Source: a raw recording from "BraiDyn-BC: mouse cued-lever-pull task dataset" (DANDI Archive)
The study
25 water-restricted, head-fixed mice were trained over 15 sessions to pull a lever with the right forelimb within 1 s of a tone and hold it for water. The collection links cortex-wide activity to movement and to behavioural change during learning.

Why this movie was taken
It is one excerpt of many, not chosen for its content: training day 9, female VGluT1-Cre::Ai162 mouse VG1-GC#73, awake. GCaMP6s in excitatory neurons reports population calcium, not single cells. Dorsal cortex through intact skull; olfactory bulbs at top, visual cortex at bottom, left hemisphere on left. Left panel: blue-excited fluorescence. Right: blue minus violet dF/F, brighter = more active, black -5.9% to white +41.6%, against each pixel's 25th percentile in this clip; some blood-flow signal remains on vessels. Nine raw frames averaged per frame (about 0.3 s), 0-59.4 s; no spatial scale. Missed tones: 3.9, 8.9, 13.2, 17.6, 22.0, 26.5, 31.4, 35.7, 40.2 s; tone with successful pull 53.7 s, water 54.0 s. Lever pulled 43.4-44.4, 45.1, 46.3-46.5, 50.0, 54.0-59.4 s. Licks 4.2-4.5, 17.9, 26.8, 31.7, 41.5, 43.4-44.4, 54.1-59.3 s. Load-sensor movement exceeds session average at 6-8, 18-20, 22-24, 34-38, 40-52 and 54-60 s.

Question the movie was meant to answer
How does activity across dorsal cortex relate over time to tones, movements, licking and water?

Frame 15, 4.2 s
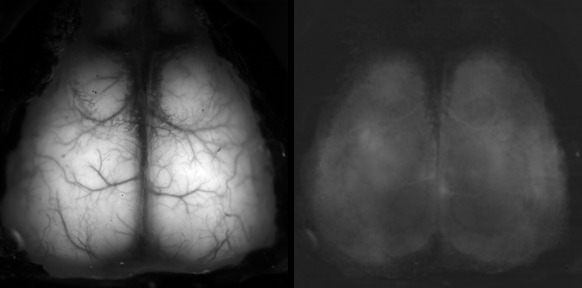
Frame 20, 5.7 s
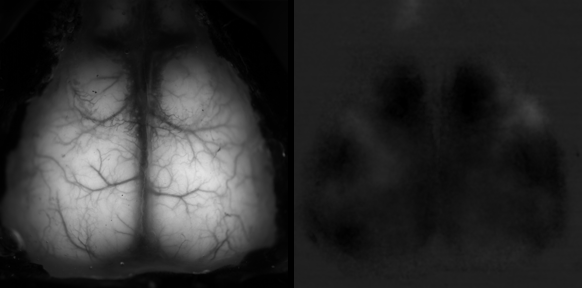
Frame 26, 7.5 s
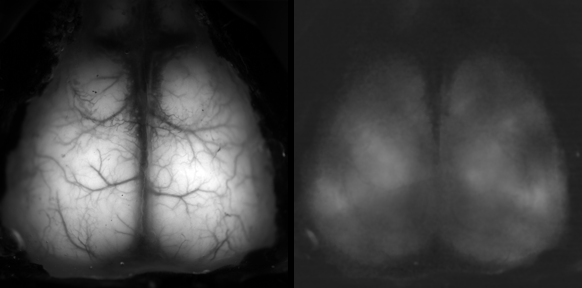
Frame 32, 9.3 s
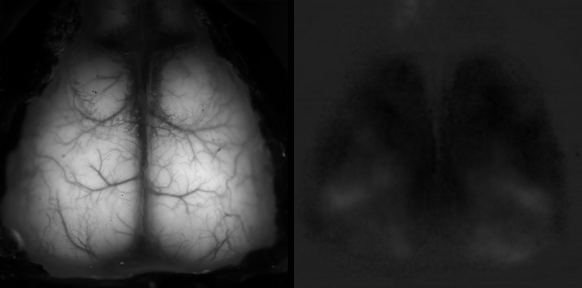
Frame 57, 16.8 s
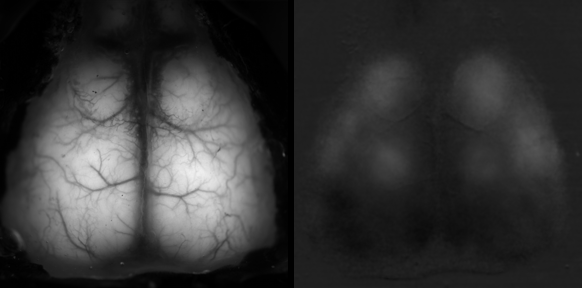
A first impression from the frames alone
Two near mirror-image maps: limb areas on with frontal-barrel cortex off, and the reverse. At 37.2-37.5 and 49.2-50.7 s the limb and posterior populations are raised while discrete frontal and probable barrel patches lie below baseline on both sides. At 28.8 s the map is close to inverted: frontal, lateral and paramedian cortex are raised around two round low patches at the probable limb areas; 9.9 s shows a weaker version without the barrel part. The same territories change sign, which suggests two competing networks rather than one graded arousal level. The cause is inferred: switching between facial or whisker and limb behaviour, mutual suppression through inhibition or thalamus, or regional blood inflow after activity. The broad co-activations at 22.5 and 27.0 s show that the competition is not obligatory.

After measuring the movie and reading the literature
Limb and frontal-barrel cortex rise together, not opposed
In head-fixed mice, limb cortex and a frontal-plus-whisker pair of cortical patches can be active separately, but in all six clips examined they mostly rise together, and the pictures showing limb cortex on while frontal cortex is below baseline depend largely on how the blood-flow signal was subtracted.

The untested part first: there was no face or paw video, no silencing and no calcium-insensitive control, so no cause can be assigned.

The first reader saw limb cortex lit while frontal and barrel cortex were dark, later almost the reverse, and proposed two competing networks. As displayed, this is correct: at 37.5 s limb is +5% and frontal and barrel about -4%; at 29.1 s frontal and barrel are about +11-12% and limb zero. The two maps correlate at -0.64.

The processing matters. The right panel is blue minus violet with equal weight. In blue alone, limb is near zero at 37.5 s and near +5% at 50.7 s. With a regression correction like the authors', limb is about -5% at 37.5, 49.5 and 50.7 s, so 0 of 3 frames remain limb-on. Regression may over-correct, but the sub-baseline contrast cannot be trusted. The 29.1 s map, and limb-on with frontal near baseline at 35.4 s, survive every version. The territories are real. Frame averaging (0.3 s) would blur but not invent them; the one-minute 25th-percentile baseline makes 'below baseline' common.

Competition predicts that one falls as the other rises. In six movies from four mice limb fell during 13 of 103 frontal-barrel rises (6 of 109 in blue), against 38-52% of all times; frontal-barrel fell in 2 of 82 limb rises. Correlations are positive in 6 of 6 movies, also after removing load, and opposed states are rarer than under time shifts in 6 of 6. That shift test shows only that shared drive dominates. Measurements on the other side: 5 of 15 rises in the main movie had a limb fall (1 of 17 in blue), and low-load limb-frontal correlation was near zero here (+0.06) and -0.15 in rec_16130905, positive in blue.

The difference between territories is modest. Limb tracks load more than frontal-barrel does in 6 of 6 movies, but the load difference between opposed states has the expected sign in only 4 of 6. Frontal decays before limb in 4 of 5 bouts, barrel in 2 of 5; the lag appears in 5 of 6 movies, 3 of 6 after regression.

The nearest known paper, PMC10592480, already reports paw cortex active in locomotion with little net frontal change, and frontal and lateral somatosensory fluctuations at rest. The source notes that secondary motor cortex recovers faster than somatosensory cortex after a pull. Nothing secure is left as new: separable territories confirmed in these clips, competition unsupported.

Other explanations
1. Mutual suppression by inhibition or thalamus (about 5%). For: displayed maps; limb -3 to -4% while frontal reaches +12% at 20.7-23.1 s in rec_16130905; limb falls in 5 of 15 frontal-barrel rises in the main movie and 4 of 18 there. Against: those falls drop to 1 of 17 and 0 of 17 in blue; the limb trough at 20.1 s preceded the frontal rise; correlations positive overall in 6 of 6. No perturbation was possible.
2. Blood-flow subtraction creates the sign contrast (about 75% as main reason for the sub-baseline 'limb on' frames at 37.5-50.7 s; about 10% for the existence of two territories). For: blue and regressed values. Against for the territories: 29.1 and 35.4 s survive in all three versions. Regression can also over-correct when blood flow follows activity, so true late limb activity is not excluded.
3. Two separately timed behaviours, limb and face/whisker: compatible, limb half supported by load, face half untested.
4. One graded arousal level (about 5%). Against: PC2 8-16% in the six movies and repeated residual structure.
5. Motion, duplicates, saturation (about 2%): checks. Clipping affects up to 7% of pixels in a frame of this clip.
6. Baseline choice: zero is each pixel's 25th percentile in one minute, so a quarter of the time is 'below baseline' by construction. Contributes to the sign-change wording.

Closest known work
Nearest, opened: PMC10592480, Cell Reports. Same: paw cortex strongly active in locomotion with minimal net anterior-lateral frontal activation; at rest, bilaterally symmetric fluctuations strongest in anterior lateral frontal, lateral somatosensory and visual cortex. Differs: wheel running, jRGECO1a, 10 s correlation windows; no limb versus frontal-barrel sign reversal in the passages read.
PMC12307678 (opened), source: faster return of secondary motor than of primary motor/somatosensory cortex after a pull; no opposition reported in what I read.
PMC5328594 (opened), eLife: barrel neurons' spike-triggered maps include barrel and motor cortex of both hemispheres, matching the frontal-barrel pairing; no limb opposition in the passages read.
PMC6284571, PMC8608657, PMC13738511 (abstracts only): general leads.
Left as new: nothing secure. The exact sign-reversed pair was not found in print, but it does not survive the tests here.

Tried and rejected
Global-signal regression: -0.82, but time-shifted unrelated signals give -0.93, so not evidence. Axis bimodality: inconclusive. Bipolar PCA maps: orthogonality forces two signs, used only to locate territories. My earlier reading that the named 37 s frames are mainly a decay-time gap was weakened by regression correction. ROIs in the three other mice were placed by eye and are approximate. Implied violet is blue minus the displayed difference and depends on an assumed camera offset near 1590, 8-bit display and some saturated left-panel pixels. The episode near 43 s has abrupt violet swings (about +5 then -13%) and limb dips as barrel peaks; it looks opponent but may be motion or blood flow. Circular shifts destroy shared drive, so that null tests independence only. Frames within a movie are autocorrelated and six clips come from four mice, so counts are descriptive. Ten literature searches found no paper stating this exact opposition.

